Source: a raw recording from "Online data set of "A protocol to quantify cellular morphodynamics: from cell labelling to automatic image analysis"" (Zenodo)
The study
A step-by-step protocol for live imaging of labelled cells, followed by segmentation, tracking and statistical description of cell shape and movement with free open-source software (Icy).

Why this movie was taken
It is example material for practising the analysis, not a test of a treatment; none is recorded. The cells are live, fluorescently labelled and amoeboid, inferred to be Entamoeba histolytica trophozoites; the file does not name the organism. Greyscale shows one fluorescence channel (named 561, taken as 561 nm excitation). The label is not recorded; a whole-cell dye such as CellTracker Red and spinning-disk confocal imaging are inferred from related studies. Single focal plane, 25x objective, 0.482 µm per pixel, field about 247 µm wide. 156 frames, about 1.04 s apart, from 0 to 160.6 s. Strain, medium, substrate and temperature are unknown. Frames were lightly smoothed and shown at one fixed contrast, with no registration or bleach correction; the brightest spots are saturated, and anything outside the focal plane is not seen. The recording was not chosen for a particular event and may be uneventful.

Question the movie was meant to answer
How, if at all, do the shape and position of each labelled cell change over time, and do cells differ from one another?

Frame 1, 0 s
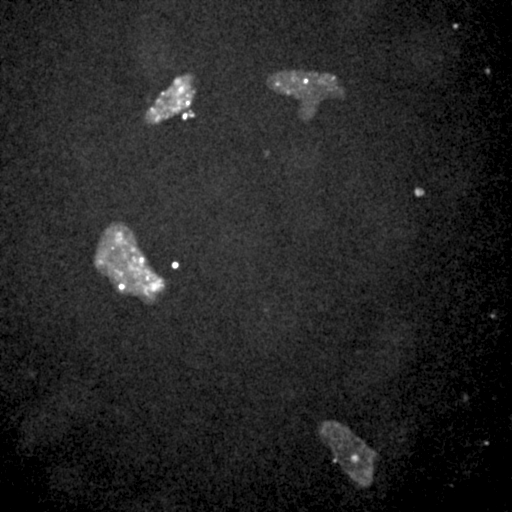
The system is four crawling amoebae, probably *Entamoeba histolytica* trophozoites, each an independent motile cell. In this species, other work shows that an actomyosin cortex squeezes the fluid cytoplasm. Where the cortex weakens or the membrane detaches from it, pressure drives out a smooth bleb that a new cortex then stabilises. Myosin II contraction pulls in the rear, the uroid. Shape is therefore a readout of where the cortex yields and where it contracts, and the movie asks how each cell's shape and position change without any recorded stimulus.

All four cells are already polarised or protruding rather than rounded up, each roughly 30–45 µm long. The T-shaped cell extends a blunt side lobe about 10 µm long, evenly stained and nearly free of granules, as expected of a pseudopod filled with cytosol. The largest cell has a smooth, granule-poor end opposite a ragged, granule-packed one, probably its front and uroid, though a single frame cannot show direction. The bright puncta are probably endocytic vesicles that concentrate the label; they are abundant in the two cells nearest each other on one side and sparse in the lowest cell, so the cells differ in load or uptake. Bright particles outside the cells may be shed material or debris.

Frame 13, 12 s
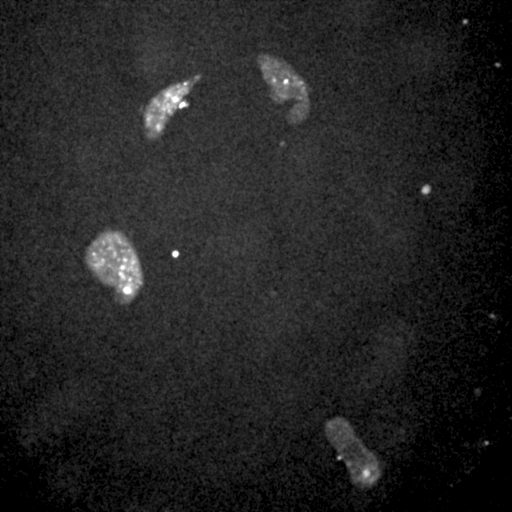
All four cells are redistributing cytoplasm within seconds, each in its own way, probably by local cortical contraction driving fluid flow into softer regions. The largest cell retracts its granule-packed end by about 10 µm, mostly by 6–8 s, and its body rounds up and bulges away from that end. This supports a contracting uroid, but the smooth end I took as the front barely advanced. A small granule-poor bulge, possibly a bleb, now lies beside the retracted end.

The T-shaped cell is the one that clearly travels. It absorbs one arm by more than 10 µm while the opposite end pushes out by about as much, so its centre shifts about 10 µm, against the sideways drift of the nearest free particle. Its side lobe persists as the hooked rear. Its granule-rich neighbour pushes out a broad end and tapers to a thin tail at the other, so its polarity is now clear. The lowest cell narrows at mid-body, and its large vesicle moves about 9 µm toward one end, outpacing the cell, which suggests internal streaming. Some free particles drift too, so small displacements may be passive.

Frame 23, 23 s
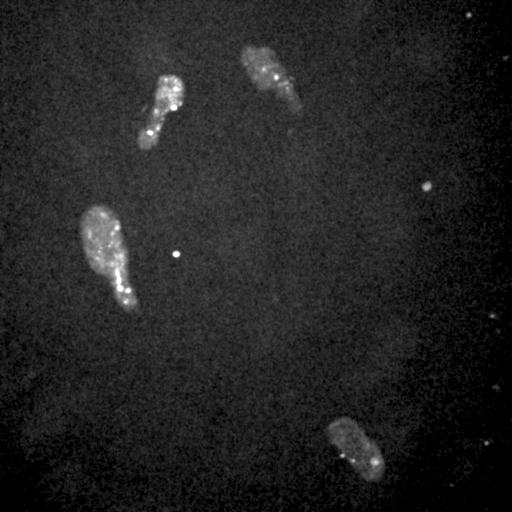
Three of the four cells now resolve competing ends into a broad lobe and a narrow one, probably because contraction at one end pushes cytoplasm into the other. In the largest cell, the small bulge beside the retracted end grows about 5 µm by 15 s and takes in granules, then stalls. The opposite smooth end advances about 12 µm, nearly half of it after 21 s, while the bulge's neck narrows into a granule-packed tail. This supports the original front–uroid reading.

The T-shaped cell keeps travelling: its leading end broadens as the hook shrinks to a thin tail, and its centre moves another 10 µm or so, so the former side lobe has become the rear. My claim of clear polarity in the granule-rich neighbour was premature: its tail shortens by 18 s and swells with granules as its former broad end thins, keeping a smooth cap. Its internal flow may be reversing, though its centre hardly moves.

The lowest cell fills in its waist with little net travel, so vigorous shape change need not mean migration.

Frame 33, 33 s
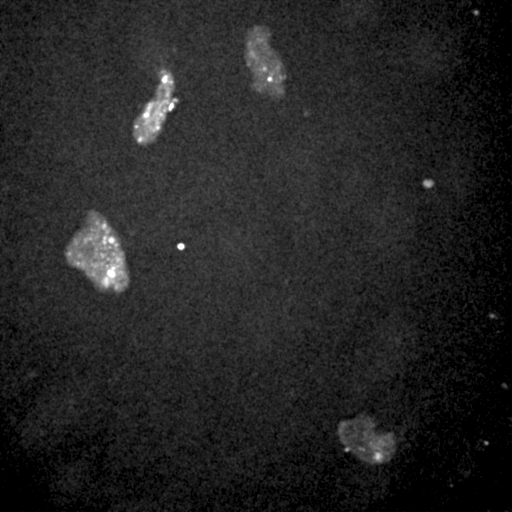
All four cells keep shifting cytoplasm, but none turns this into clear travel: their centres move only about 3–6 µm, within the 2–12 µm that free particles drift. The T-shaped cell slows after moving about 20 µm by 23 s. Its smooth end still advances about 10 µm while the opposite tail shortens by a similar distance. One bright vesicle hardly moves and ends up nearer the rear, as if the cell flowed past it.

The largest cell holds its granule-packed tail until about 28 s, then quickly absorbs most of it. The front tip stalls and narrows, and from 30 s a broad lobe pushes about 7–10 µm from the flank. Pressure from a contracting rear probably found softer cortex there, so my front–uroid axis predicts rear contraction better than direction of advance.

The lowest cell also opens a flank lobe of about 10 µm, mostly by 28 s, while its vesicle-bearing end draws in, leaving a notch.

The granule-rich neighbour sends its cytoplasm back again. The end that swelled by 23 s thins after 27 s, and the end that was broad at 12 s is broad once more, so the flow reversal was brief and the earlier polarity returns.

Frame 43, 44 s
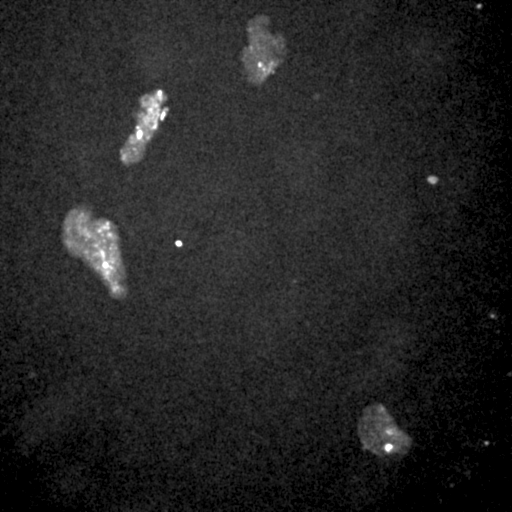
Coordinated front advance and rear retraction now carry the granule-rich neighbour: its front gains about 11–12 µm and its centre about 9 µm, against the direction in which free particles drift. Its broad end advances steadily at about 1 µm/s, while the narrow end lags and then pulls in fastest after 41 s. The leading end is the one that was already pushing out at 12 s, so the cell has resumed its earlier direction after a brief back-flow. A bright oblong body at its flank moves about 6 µm with it against the drift, so the two are probably attached.

The largest cell reabsorbs its flank lobe by 36 s and narrows its granule-packed rear into a tail by 38 s. A granule-poor lobe then opens between that flank and the former tip and keeps growing, probably where rear-driven pressure found yielding cortex. The former tip, now granule-filled, withdraws slightly.

The T-shaped cell draws its rear in by about 6 µm and broadens first; its front pushes out a 5 µm knob only after 41 s, so retraction can precede protrusion.

The lowest cell fills its notch and withdraws one side by 38 s, then extends the opposite side, finally shifting about 8–9 µm.

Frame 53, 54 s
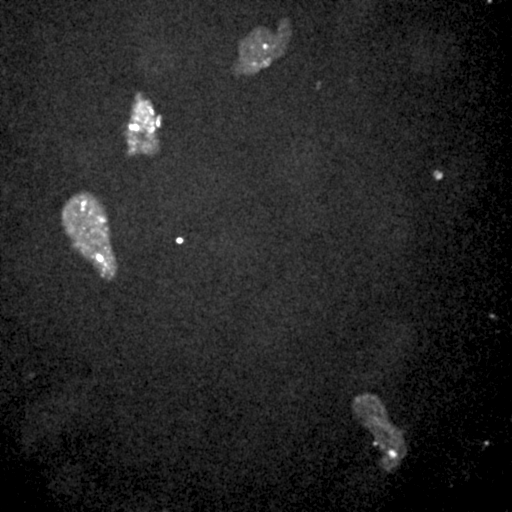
Cytoplasm pushed into one front keeps the largest cell moving, while the other three divide it between competing ends. The largest cell's new lobe advances about 6–7 µm by 49 s, absorbs the notch beside the former tip, then stalls; its tail holds until 47 s and retracts about 9 µm. Bright streaks run along the cell at 46–48 s and granules reach the previously granule-poor front by 50 s, so endoplasm probably streams forward as the rear contracts. Here protrusion leads and retraction follows, the opposite of the T-shaped cell's earlier order.

The granule-rich neighbour's advance lapses. Its rear shortens until 49 s, but its front withdraws slightly and spreads into two corners, and a thin point emerges at the rear from 52 s.

The T-shaped cell absorbs its knob by 49 s and extends a finger about 10 µm long from another site. Its bright vesicle moves inward about 9 µm, so it no longer lags.

The lowest cell extends both ends around a waist, reaching about 41 µm with little net travel.

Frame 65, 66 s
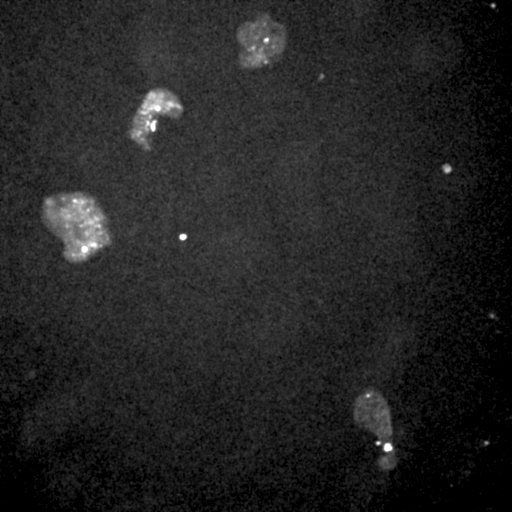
Polarity proves short-lived again: each cell redirects cytoplasm within about 10 s. The largest cell absorbs its tail by 60 s (about 7 µm) while its front gains a few micrometres and stalls. A granule-poor lobe then bursts about 8 µm from a corner of the retracted rear by 62 s, so even a recently contracting uroid region can yield. A second lobe opens on the same flank and extends about 10 µm by 66 s as the first shrinks and the old front withdraws, probably competing for the same pressurised cytoplasm.

The granule-rich neighbour now reverses its travel. Its pointed rear broadens by 58 s and curves sideways into a hook, while the former front thins to a tail and its centre shifts about 8 µm back. It bends around a bright oblong body that barely moves, perhaps an external particle rather than a vesicle.

The T-shaped cell draws in its finger and tail, becoming compact with several low lobes. The lowest cell fills one end and thins the other to a vesicle-bearing neck with a small bulb, yet hardly shortens, suggesting internal transfer or a held rear.

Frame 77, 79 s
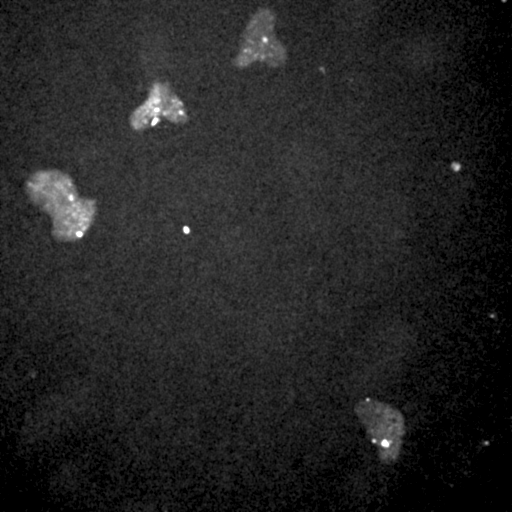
The largest cell now shows rounding followed by sudden release. Until 73 s it withdraws its corners and mixes granules through a compact body, probably as its cortex contracts more uniformly. A granule-poor lobe then advances about 9 µm within roughly 2 s, a speed and smoothness suggesting a bleb. The lobe initially has a narrow neck; by 79 s it widens, bends and takes in granules as the neck opens and the opposite side draws in. The whole cell shifts about 12 µm, beyond the local particle drift of 3–4 µm.

The granule-rich neighbour pushes out one arm by 70 s and holds a two-armed arc, then abandons both directions: its arms draw in while a third lobe rises about 7 µm from the convex side by 79 s. The oblong body stays in the concavity, still consistent with an external particle.

The T-shaped cell extends a side tail, then partly retracts it and elongates at another site. The lowest cell refills its neck and bulges from one flank by 73 s, confirming that the bulb had remained connected.

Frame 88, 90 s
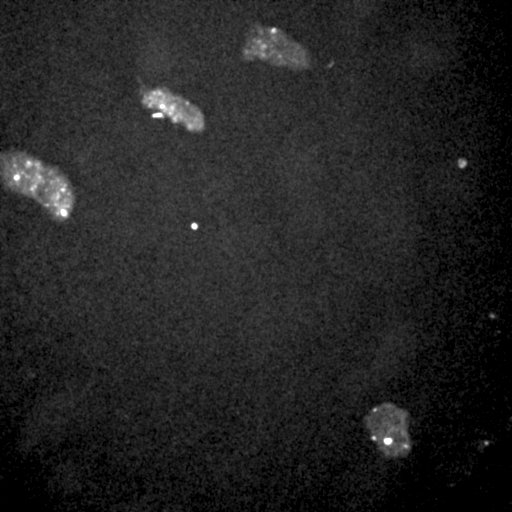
Three cells now turn competing lobes into a single axis, probably because contraction elsewhere channels cytoplasm into one yielding end. In the largest cell the neck opens by 81 s and granules fill the former bleb-like lobe, which becomes the front. It advances through small renewed bulges at 83 and 86 s and reaches the field edge by 88 s. The rear vesicle follows about 13 µm, over half of it after 86 s and sideways against the nearby particle's 4 µm drift, so this is real migration, with protrusion leading and retraction catching up.

The granule-rich neighbour loses one arm and absorbs the third lobe that looked like a new direction. The remaining arm then extends about 9 µm behind a granule-poor tip. What looks like a thin thread at its other end by 88–90 s is probably not part of the cell: a small, faint free particle had drifted beside it since about 70 s and passes there now. The oblong body rotates and lies outside the cell outline, strengthening the external-particle reading.

The T-shaped cell withdraws its apex and extends a smooth flank corner about 11 µm, with granules behind. The lowest cell becomes compact without travelling.

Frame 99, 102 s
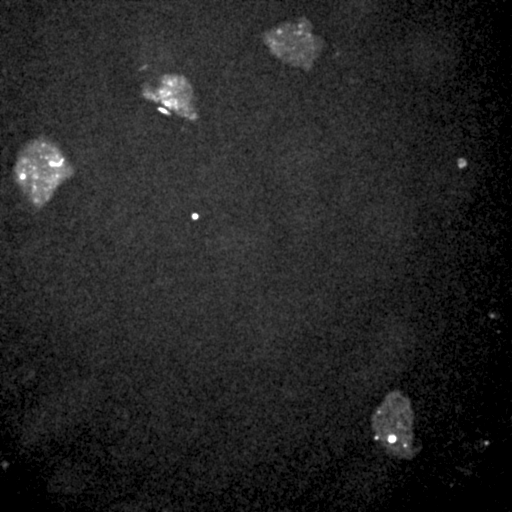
Three cells abandon the axes they had just formed, probably because pressure finds a new weak flank once the old front stalls. The largest cell withdraws from the field edge and rounds up by 94 s. A granule-poor lobe erupts from its flank at 95 s and reaches full size within about 2 s, though small granules spread evenly through it only by about 102 s. Its former rear vesicle rushes toward the new side, smeared into a roughly 11 µm arc at 97 s. The vesicle looks compact again at 99 s, so the arc is probably motion blur from endoplasm streaming at around 10 µm/s or more. The other bright vesicle barely moves, so flow is local. A second streak accompanies a new corner at 102 s.

The granule-rich neighbour's arm stalls, then thins to a tail as a lobe rises from the convex flank by 97 s. The faint thread-like body now lies clear of the cell and tumbles as it drifts, which supports a free particle rather than a retraction fibre.

The T-shaped cell opens a flank lobe at 94 s and draws in one end by about 10 µm, becoming many-cornered. The lowest cell steadily extends one smooth end about 6 µm, its large vesicle lagging.

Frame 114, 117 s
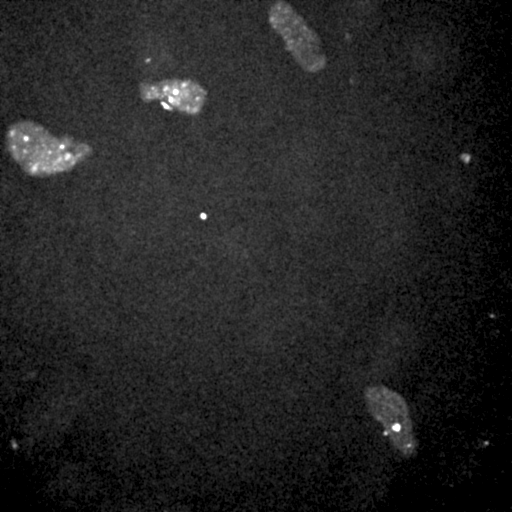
The largest cell commits to one front and reverses within seconds, repeating the pattern of a new weak flank opening as the old front stalls. The corner seen with the second vesicle streak becomes a lobe that advances about 8 µm by 104 s, fitting local streaming into a yielding site, then slows. At 110 s a granule-poor lobe opens on the opposite flank; it broadens by 112 s, receives granules by 114 s, and leaves the former front as a tail.

The granule-rich neighbour refills the arm I had described as a tail and absorbs the competing convex lobe. The arm gains only about 4 µm before its end broadens and swings sideways at 117 s.

The T-shaped cell yields at both ends at once. A faint, granule-poor lobe bursts about 8 µm from one end by 107 s, probably a bleb, with two bright vesicles gathered at its neck until it fills by about 110 s. The other end pushes out a finger of similar length, then holds, and the cell stretches into a smooth rod about 42 µm long reaching the field edge, elongating more than it migrates.

The lowest cell swings its broad end sideways by about 11 µm while the opposite end narrows but holds. Its large vesicle moves 5–6 µm forward, so endoplasm probably catches up; its small net shift, about 4 µm, is no more than free particles drift.

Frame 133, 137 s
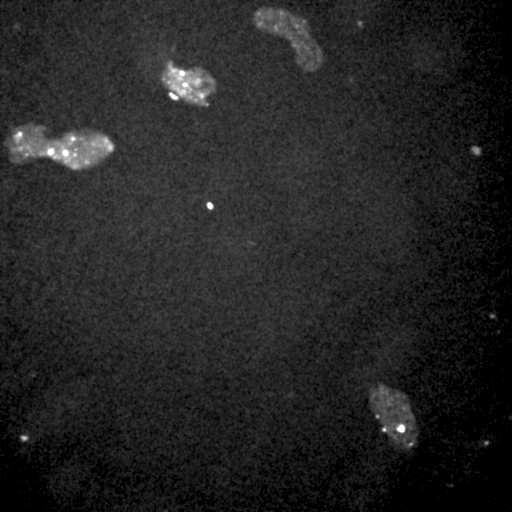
The largest cell turns out not to have committed to one front: the tail I described at 117 s refills into a broad lobe by 120 s while the opposite end reaches the field edge. Both lobes then share the cytoplasm, and the waist tightens into a neck by 131 s, probably through local cortical contraction. From 134 s one lobe advances about 9 µm and two bright vesicles move a similar distance toward and into it. The neck therefore still carries flow, arguing against completed division, though the movie cannot exclude an attempt.

The granule-rich neighbour abandons its arm and rounds up by 126 s, then becomes ragged with thin points. The oblong body shifts about 6 µm, much like the nearby free particle and the cell itself, so most of this displacement may be passive drift. Because the same body followed the cell against the drift at 33–54 s, it is probably attached outside the cell rather than floating freely.

The T-shaped cell opens and absorbs a flank lobe, then bends as one end swings sideways and the other stays nearly in place. The lowest cell fills its narrow end with little travel, while its large vesicle barely moves.

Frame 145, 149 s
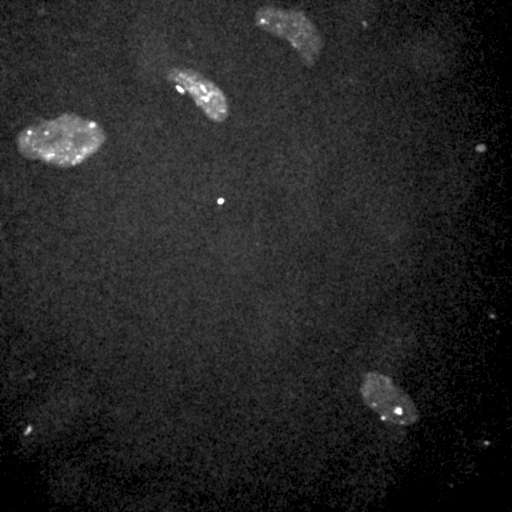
The largest cell reunites its two lobes, so the 134–137 s advance became refilling rather than separation. Through 141 s the neck persists; by 143 s a smooth, granule-poor bulge opens on the flank beside it while granules stay along the opposite side. Cytoplasm probably entered a yielding flank faster than granules could follow. The neck widens by 145 s, and the remaining notch disappears by 149 s, leaving a compact body about 43 µm long. This weakens the division-attempt idea.

The granule-rich neighbour repolarises: a granule-poor tip appears around 143 s, vesicles follow, and the front gains about 10 µm, partly against the local drift. The oblong body still drifts roughly like the free particle.

The lowest cell migrates about 8–9 µm, leaning sideways against the 2–6 µm that free particles drift. Its front broadens by 143 s, then its rear draws in, with the large vesicle keeping pace, so protrusion leads retraction.

The T-shaped cell pools cytoplasm at mid-body as one end tapers, with little travel.

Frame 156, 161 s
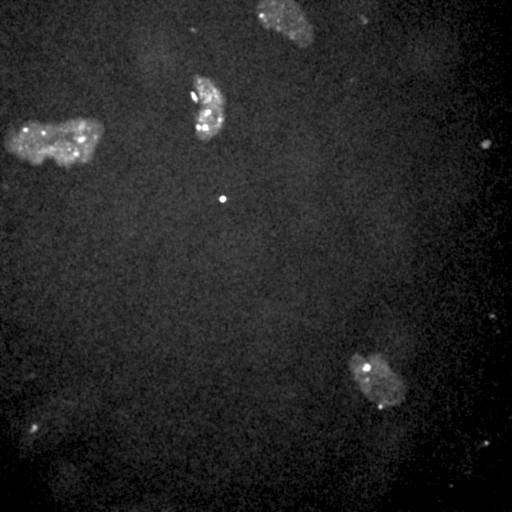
Endoplasm streams from rear to front in the lowest cell, probably because rear contraction drives fluid into a yielding front. Its large vesicle travels about 26 µm, mostly by 155 s, while the cell shifts only about 11 µm; free particles drift just 1–3 µm and the other way sideways, so the cell is actively migrating. A new lobe swells from the front by 153–155 s, then the tapered rear draws in; by 161 s a notch divides the front.

The granule-rich neighbour migrates too: its front advances about 7 µm by 153 s and slows as its rear is pulled in by about 13 µm. The oblong body follows that rear for about 8 µm while the free particle moves about 1 µm, which supports attachment to the cell.

The largest cell squares off, then extends one granule-poor end about 6 µm past nearly stationary vesicles, elongating without its other end following. The T-shaped cell retracts its tail about 7 µm as its body crosses the field edge, hiding any front advance.

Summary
Each amoeba behaves as a pressurised bag of fluid whose cortex contracts in one place and yields in another. Contraction and yielding are inferred, since neither actin nor myosin is labelled; in *E. histolytica* on glass, pressure gradients along the direction of motion help fill blebs and pseudopods (PMC11302856). From the start, all four cells moved cytoplasm between competing lobes. The T-shaped cell travelled first, about 20 µm by 23 s, as its side lobe became a shrinking tail. The granule-rich neighbour sent cytoplasm from end to end and back by 33 s, advanced against the drift in its earlier direction by 44 s, and reversed its travel only after 54 s. Axes rarely lasted more than 10–20 s. The largest cell rounded up and burst out a bleb-like, granule-poor lobe near 75 s, followed it to the field edge by 88 s, then reversed from 95 s. It narrowed to a neck by 131 s and reunited by 149 s without dividing. The T-shaped cell burst out a similar lobe near 107 s. The lowest cell crept about 18 µm by 44 s, then mostly changed shape until 137 s, and finally advanced clearly as vesicle-bearing endoplasm streamed forward by 155 s. Protrusion sometimes led and retraction followed, and sometimes the reverse.

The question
Partly answered. Every cell changed shape within seconds and differed in how well it turned this into travel. Between 0 and 161 s the net displacement was roughly 68 µm for the largest cell, 37 µm for the lowest and 17 µm for the granule-rich neighbour; the T-shaped cell moved at least 30 µm but left the field in part. However, free particles drifted about 40 µm or more in a broadly common direction, while others never moved and are probably stuck down. Some displacement along that drift may therefore be passive. The clearest active travel runs against it: the largest cell's 41 µm sideways by about 90 s, the T-shaped cell's first 23 s, the granule-rich neighbour at 33–44 s and the lowest cell after 149 s. A second untreated recording also shows one cell moving about 50 µm in a minute, with streaking vesicles, while others stay within 10 µm. Cells without treatment cannot explain the differences.

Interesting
First, an oblong body stays at the granule-rich neighbour's margin throughout and followed the cell against the drift at 33–54 s and after 149 s; a small particle likewise rides the lowest cell's edge. They may be adherent prey, debris or shed material held without uptake. Attachment is likely, identity unknown. A membrane dye with z-stacks, or added beads, would test attachment and uptake.

Second, three new lobes of the largest cell started granule-poor and took about 4–6 s to become as granular as the body (from 75, 95 and 110 s), and vesicles can rush while others stand still (97 s). In bleb models an old cortex persists under the new membrane before it is degraded (PMC12699424), and it could sieve organelles. I am fairly confident of the delay, less so of the cause. Imaging labelled actin, membrane and vesicles together, with myosin II inhibition, would test it.

Third, the largest cell's just-retracted rear produced a lobe at 62 s. A contracted uroid may detach membrane or soften quickly. One clear case makes this tentative; tracking myosin II while laser-ablating cortex locally would test it.

